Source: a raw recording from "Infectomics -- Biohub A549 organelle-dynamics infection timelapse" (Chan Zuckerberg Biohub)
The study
Live A549 human lung adenocarcinoma cells carrying fluorescent reporters were filmed in 3D on Mantis, a combined label-free and light-sheet fluorescence microscope. With this marker there are three conditions, 81 fields each: uninfected (well B2), dengue virus at MOI 5 (B3) and Zika virus at MOI 5 (B4).

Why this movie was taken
It is one field of the dengue well, part of a systematic collection and not chosen for what it shows. Left panel: fluorescence, green = CAAX-mScarlet (plasma membrane), magenta = H2B-IFP (nucleus). Right panel: label-free phase of the same field, one plane. No channel reports which cells are infected. 11 frames, 120 min apart, from 5 h to 25 h after infection, taking the archive's 'hours post perturbation' as the first frame; 0.260 µm per pixel. Fluorescence is a projection that may not span the cells' whole depth, reduced in size, gamma 0.7, fixed contrast; the brightest parts can saturate. Bleaching, drift and focus are not corrected. Fields of one well can overlap, so they are not independent replicates.

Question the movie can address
What, if anything, changes in the shape, membrane, nuclei, number and behaviour of cells in a dengue-exposed well over this period?

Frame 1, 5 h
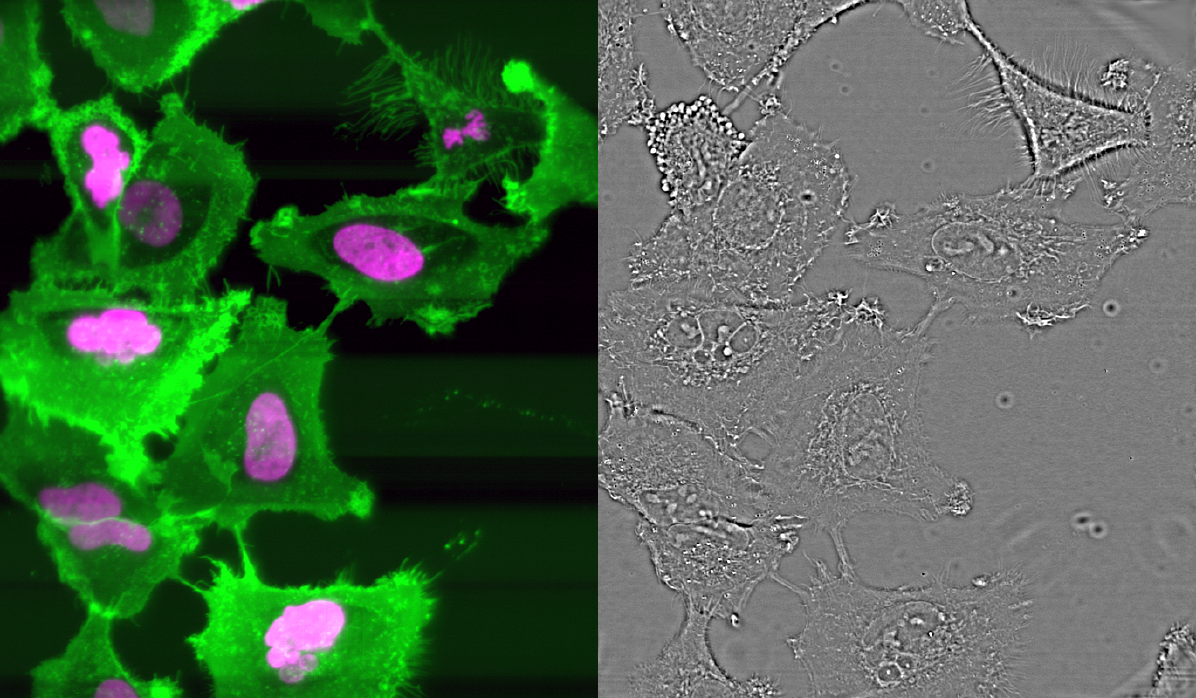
A549 cells are lung adenocarcinoma cells that crawl and divide as a loose epithelial sheet. CAAX-mScarlet, lipid-anchored to the inner face of the plasma membrane, outlines their ruffles and protrusions, while H2B-IFP marks chromatin. Dengue virus is known to enter by endocytosis, fuse in acidic endosomes and replicate on remodelled ER membranes in the cytoplasm. Neither reporter follows those steps, so the movie can only probe downstream effects on shape, adhesion, division and survival. MOI 5 should expose nearly every cell, but which are infected is unknown.

At 5 h, probably before much progeny virus is released, most cells are well spread and attached, with ruffled edges, fine protrusions and thin membrane bridges to neighbours. Membrane puncta on the bare substrate are probably trails left by migrating cells. The upper-right cell has drawn in its edges, leaving a fringe of retraction fibres, and its chromatin is a small irregular clump. This fits early mitosis, although dying-cell condensation is possible. A compact neighbour at upper left is covered in bleb-like beads around a bright, lobed nucleus, so it may be stressed or dying. Other lobed nuclei sit in well-spread cells, and A549 nuclei are often irregular, so none of this can yet be assigned to dengue.

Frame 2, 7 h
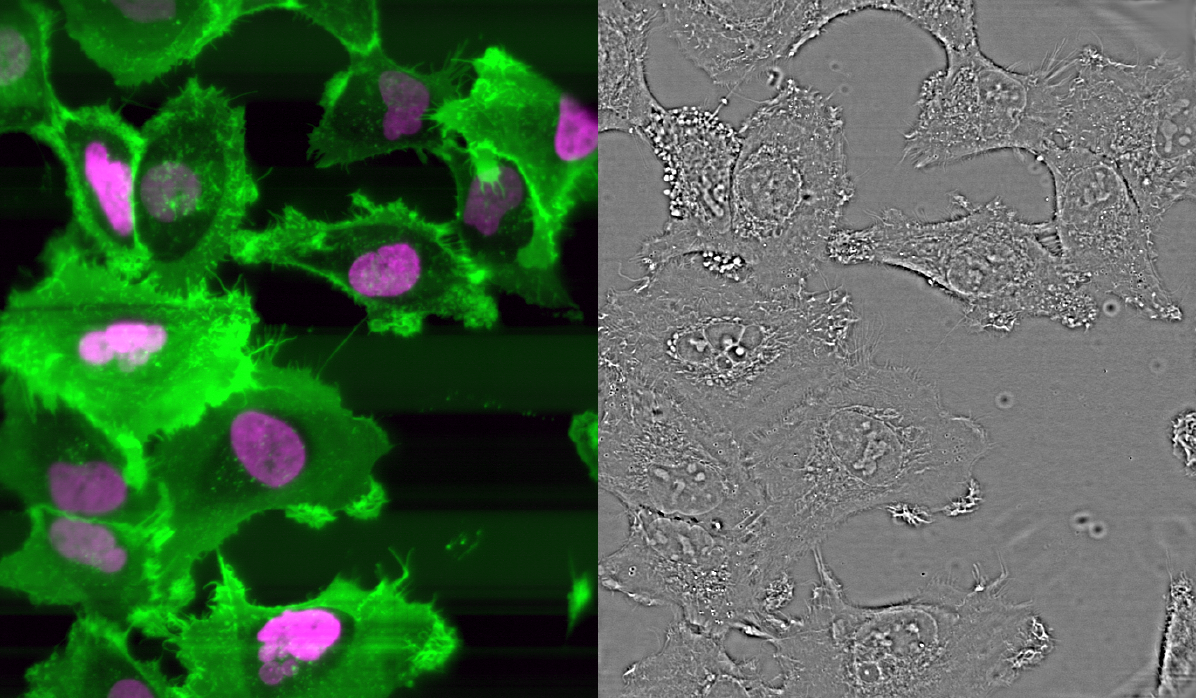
The population is still migrating and dividing, with no obvious cytopathic change. The upper-right cell with clumped chromatin has been replaced by two spread cells with similarly dim, decondensed nuclei. They are most likely its daughters, which supports mitosis over death, although the two-hour gap hides the division itself. The retraction fibres would then have anchored the rounding mother and helped guide respreading, as in other adherent cells.

The central cell has reoriented, extending a broad lamella into the free space with ruffles at its lower edge. Its bridge to the upper neighbour has thinned to a thread, probably as the two cells pulled apart. Actin-driven protrusion and adhesion turnover therefore seem intact.

The beaded upper-left cell remains attached, with a longer, smoother nucleus, which weakens the idea that it was dying. The brightest lobed nuclei keep their shape in well-spread cells, so lobing alone is not a sign of imminent death. Infection may be progressing in the cytoplasm, unseen by these reporters.

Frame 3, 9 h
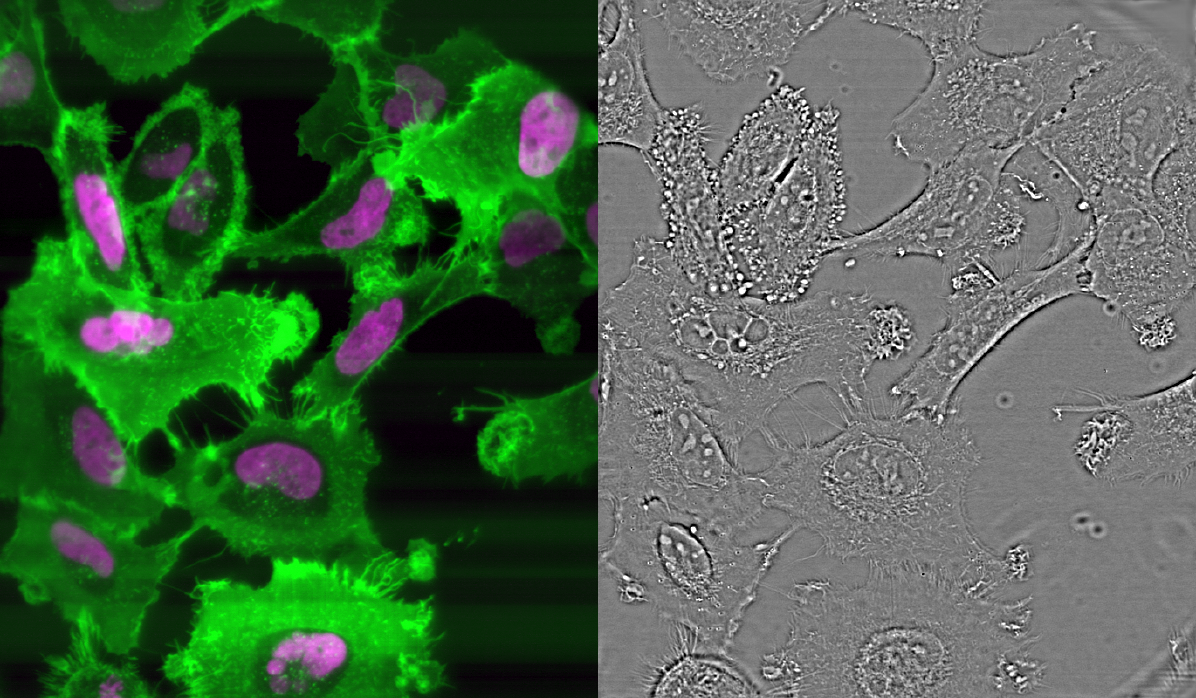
The population is still proliferating: two cells have probably divided within this interval and a third is in mitosis. At the lower-left edge of the field a cell has rounded up, drawing out retraction fibres, and its smooth nucleus has become a small striated H2B-IFP clump, as in early mitosis.

The cell that lay above centre is replaced by two slender cells with parallel nuclei of matching H2B-IFP brightness, already pulled apart and attached to neighbours. At upper left, the broad cell beside the beaded one is now a close pair with smaller, similarly dim nuclei and a CAAX-mScarlet boundary between them. These two mitoses fell between frames, so parentage is inferred. If correct, both mothers rounded, segregated chromatin and completed cytokinesis in under two hours, so neither was blocked in the cycle by 9 h.

The upper-left pair is compact, with beads along its margins like the adjacent cell's. Incomplete respreading may explain this, while stress remains possible.

Elsewhere, cells extend ruffled lobes into open space, and one advances from the right edge. Threads span a new gap between two left-hand neighbours, probably retraction fibres or persisting adhesions. No cell shows clear death, but this cannot tell whether these cells are uninfected or simply early in infection.

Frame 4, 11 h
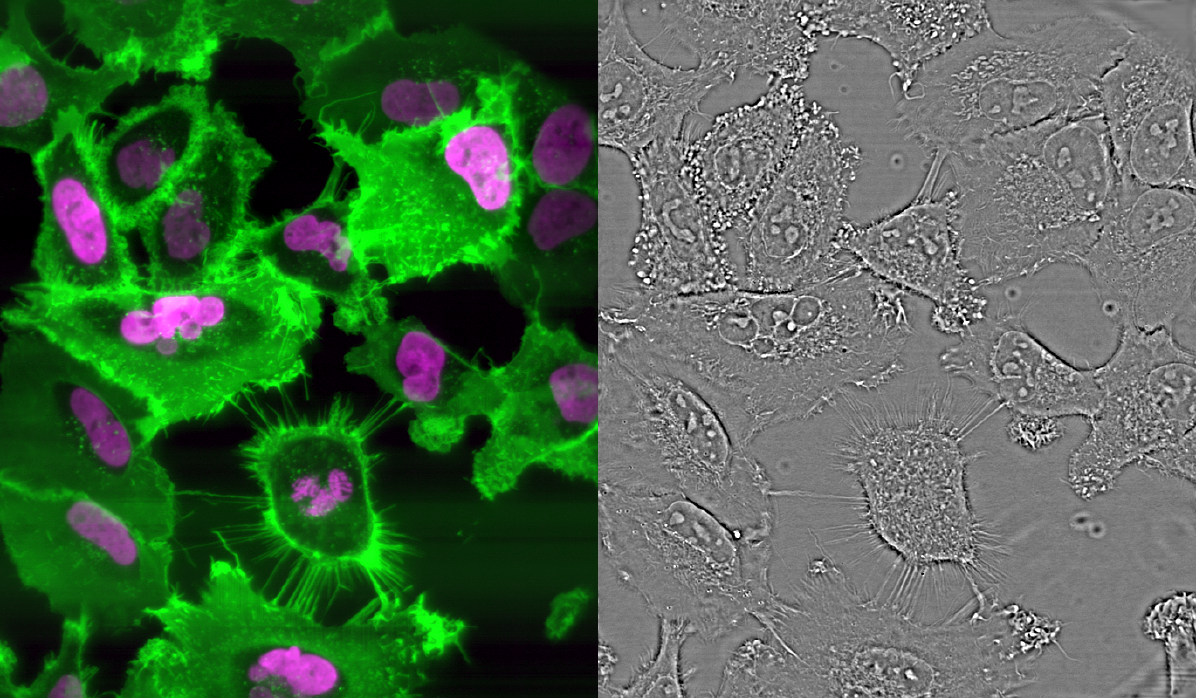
The lower central cell has entered mitosis, so a cell in this virus-exposed well still commits to division at 11 h. Its smooth interphase nucleus has become a striated, irregular C-shaped H2B-IFP mass, and phase no longer shows a nuclear outline or nucleoli. This fits prometaphase, with chromosomes not yet aligned. As the cell drew in its margins, adhesions probably held on, pulling the membrane into radiating retraction fibres, some reaching neighbours.

The two upper-left cells have larger nuclei with clear nucleoli, which supports the idea that they are daughters back in interphase. Their margins remain beaded, however, and beads now edge cells at the top too, so incomplete respreading is not a full explanation.

The slender central pair has shortened, and both nuclei are now indented or lobed. The left cell's bright nucleus shows several rounded lobes and small satellite bodies in H2B-IFP. They are not new: phase already outlined separate compartments at 5 h, when saturated H2B-IFP signal hid them. The cell stays spread, so a long-standing micronucleated or multilobed nucleus is likelier than late apoptosis. None of these changes can be assigned to dengue.

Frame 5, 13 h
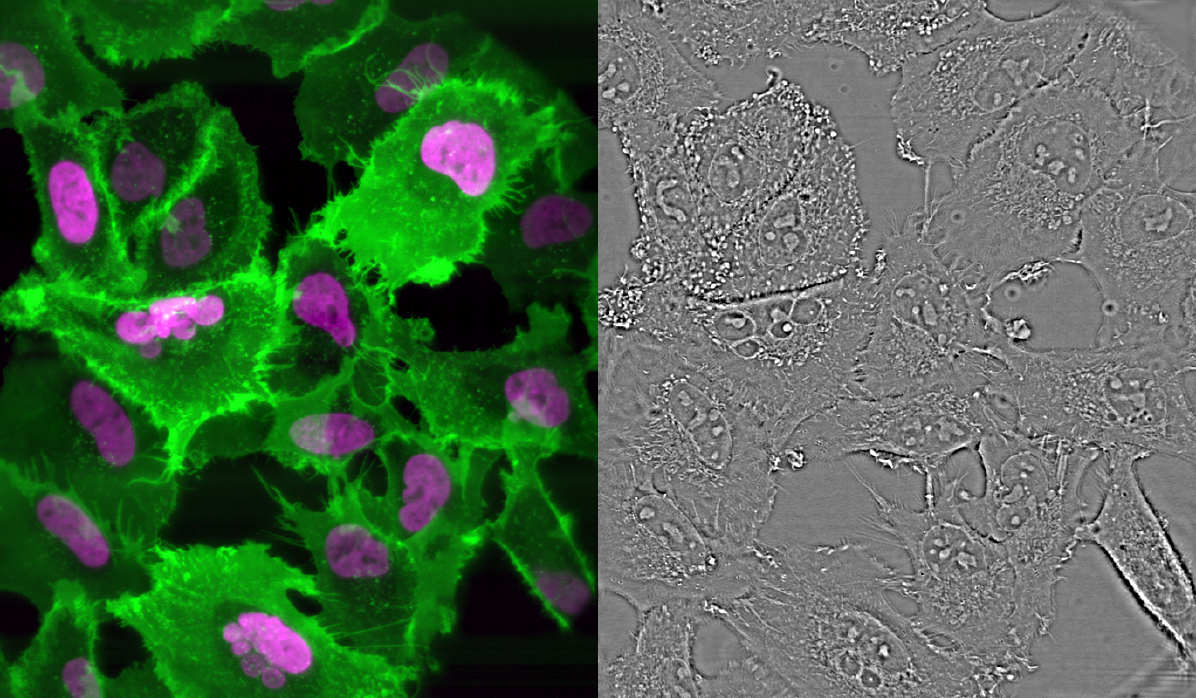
The dividing lower cell has most likely completed mitosis. Its condensed chromosomes and rounded outline are gone, and the site is now filled by spread cells with decondensed nuclei and nucleoli visible in phase. Anaphase and cytokinesis fell between frames and neighbours moved in, so which two of the three nuclei around the site are sisters is uncertain: the lowest one is probably a daughter, its sister either the oval nucleus above it or the notched one beside it. A prolonged mitotic arrest by 13 h is unlikely for this cell.

The upper member of the central pair has moved down and flattened, and its nucleus is smoother but tapered, so its 11 h indentations were partly reversible. It has lost most of its marginal beads, so beading need not lead to death; the upper-left group stays beaded. The other member cannot be followed with confidence. The notched nucleus resembles its two-lobed shape at 11 h, so recovery of that nucleus is not established. The right-hand cell extends a broad lamella toward the centre.

The left cell keeps its separate nuclear lobes, and the bottom cell's nucleus bears several small round bodies. Both remain attached, which favours stable nuclear abnormality, perhaps from earlier missegregation, over apoptosis. No clear dengue cytopathic effect is visible.

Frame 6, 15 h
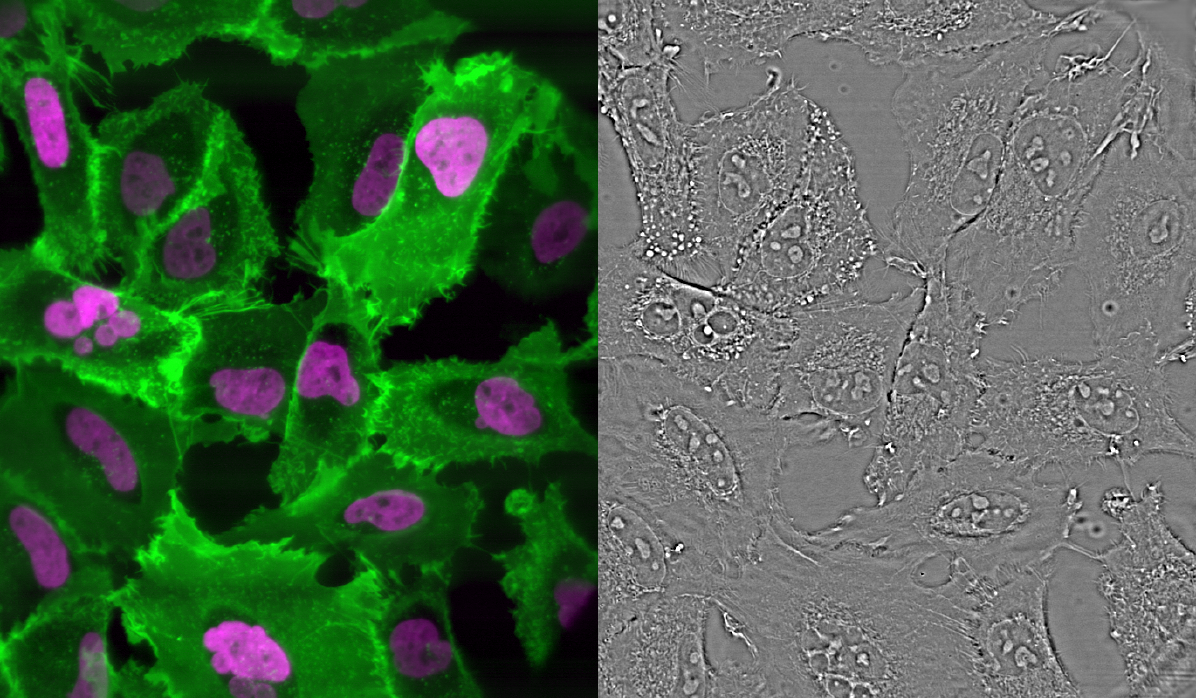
The cells are rearranging rather than dividing or dying: I see no new mitotic figure and no clear loss of a cell. The left cell with separate nuclear lobes has pulled away from its right-hand neighbour, leaving a sheaf of stretched membrane fibres that were probably adhesion-anchored as its edge retracted. A thin, flat cell, most likely the one with the oval nucleus at 13 h, has moved into the vacated space, while the cell with the tapered nucleus has slid down alongside it. That nucleus keeps its tapered lobe, so some of its distortion persists.

The cells with the notched and lowest nuclei have moved apart, though the two-hour gap makes their tracks uncertain. The bottom cell has sent a broad lamella into the central gap, so protrusion and adhesion turnover persist.

The lobed cell's nuclear bodies have spread farther apart, yet it stays attached, favouring stable micronuclei over apoptotic fragmentation. The upper-left margins remain beaded. The slender lower-right cell has become ragged, with a rounded knob at its tip, possibly retraction or early stress, not specifically dengue.

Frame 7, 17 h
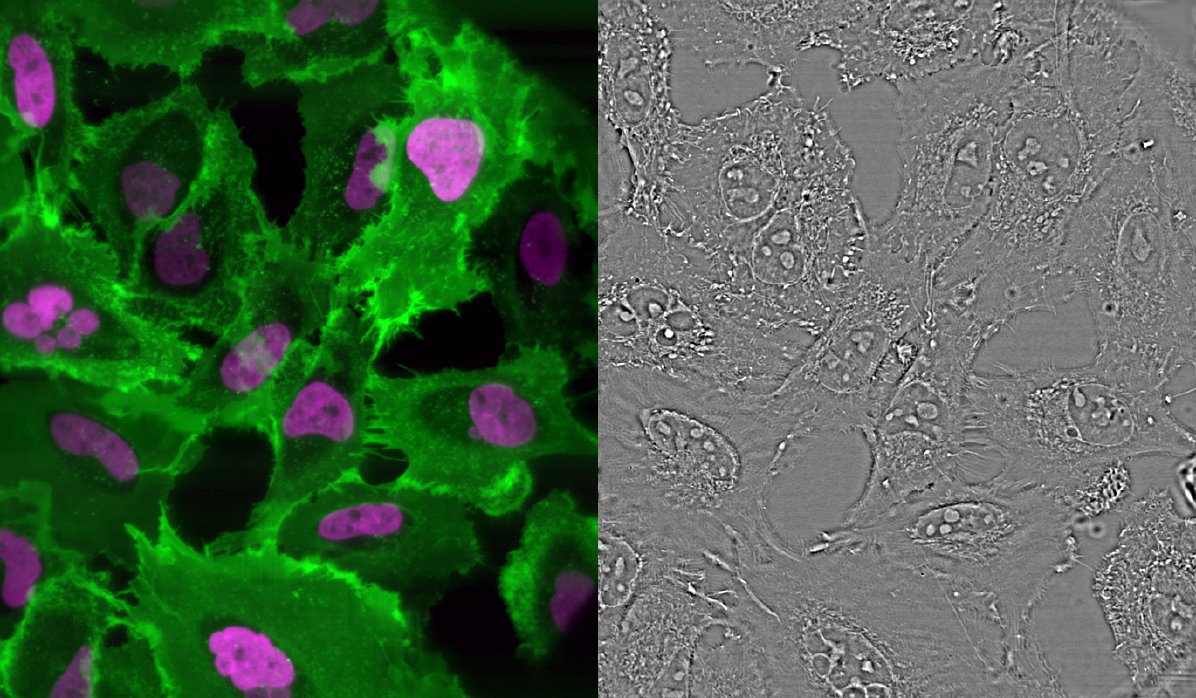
The cells are closing gaps and respreading, again with no mitotic figure. The upper-left pair has flattened and extended toward its neighbours, and most of the refractile beads along its margins have gone in phase. That weakens stress or impending death as an explanation for the long-lived beading; these were more likely reversible blebs or ruffles on poorly spread edges.

The lobed cell has re-advanced, so the stretched fibres at its edge are gone, while its nuclear bodies persist in the same grouping, further favouring stable micronuclei. The oval-nucleus cell has narrowed between its neighbours, and CAAX-mScarlet now overlies its nucleus, probably overlapping lamellae seen in projection. The nucleus of the cell below it has lost its tapered lobe, so that distortion was reversible too.

The ragged lower-right cell is broader, which argues against early death. A neighbouring nucleus near the lower edge is no longer in view; migration out is likely, but loss by death cannot be excluded. No dengue-specific effect is evident.

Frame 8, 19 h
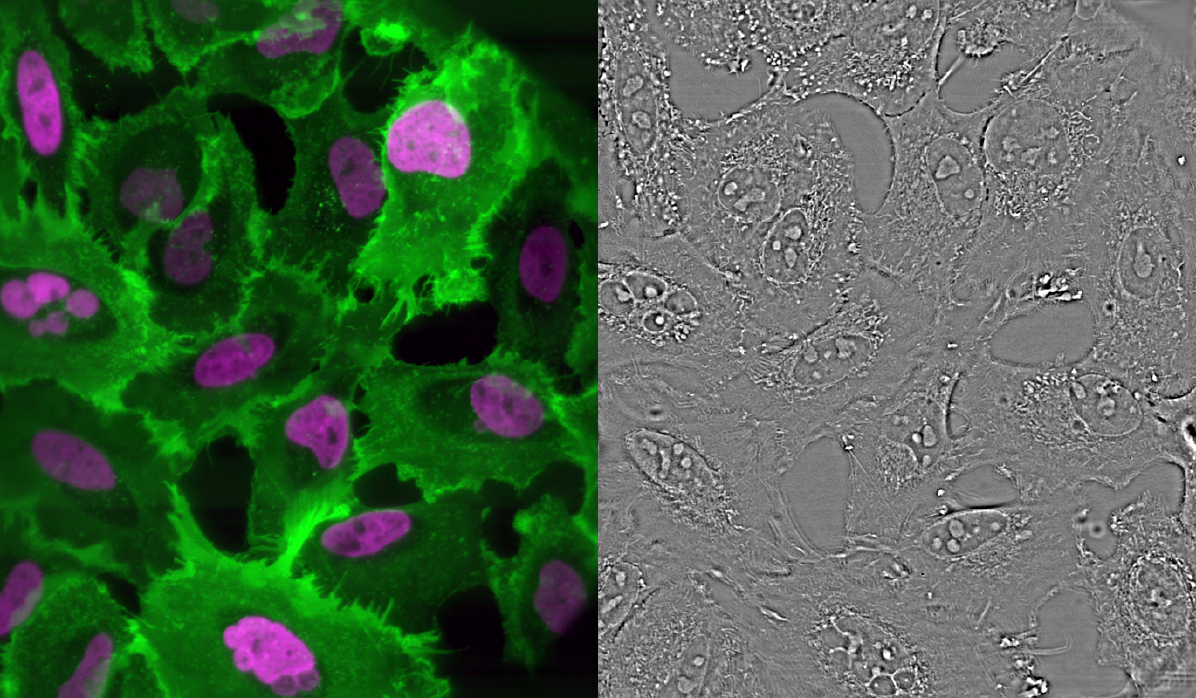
The cells are still closing gaps and pulling on one another, with no mitotic figure or clear death by 19 h. The oval-nucleus cell has broadened, and the CAAX-mScarlet over its nucleus has largely gone, which supports transient overlap by a neighbour's lamella or folded membrane. Several remaining gaps now have smooth, concave rims, probably edges held taut by contractile actin between adhesions.

Where the bottom cell meets the central cells, a ribbed, fan-shaped membrane band has appeared, most likely a protrusion or folded overlap under tension. The nucleus of the central cell just above has tapered toward the band again, so the 17 h recovery was only temporary: its shape probably tracks changing confinement and cytoskeletal pull.

The lower upper-left nucleus has become notched, but its cell stays spread with visible nucleoli. The multilobed left nucleus also persists in an attached cell. Neither indicates death or a dengue-specific effect.

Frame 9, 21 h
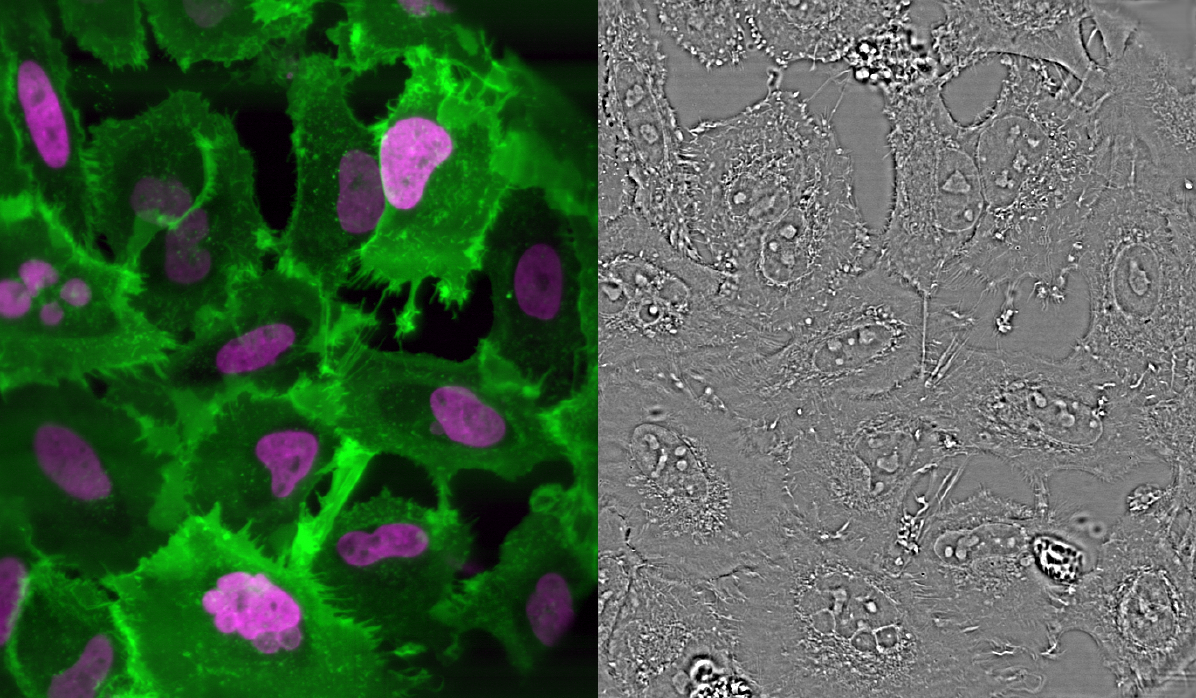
The sheet is still remodelling, but the first plausible cell death now appears. At the top, the cell whose nucleus was in view at 19 h has gone, leaving a wider gap and a refractile cluster of vesicle-like bodies in phase with only faint H2B-IFP. This fits apoptotic blebbing and detachment, though the cell may have migrated out and the cluster may be debris. Compact refractile bodies also appear at the bottom and over the lower-right cell, where no cell visibly died. They probably floated in, perhaps as dead-cell remnants. Dengue is one possible cause, but so is ordinary culture death.

The tapered-nucleus cell has spread across the central gap. The ribbed band is now a taut strap between the bottom cell and its upper-right neighbour, with a gap opening beside it. The adjacent nucleus has become waisted, probably as its cell retracted. The left cell's nuclear bodies are more separated and the bottom nucleus looks more lobed, yet both cells stay spread, so apoptosis remains unlikely in either.

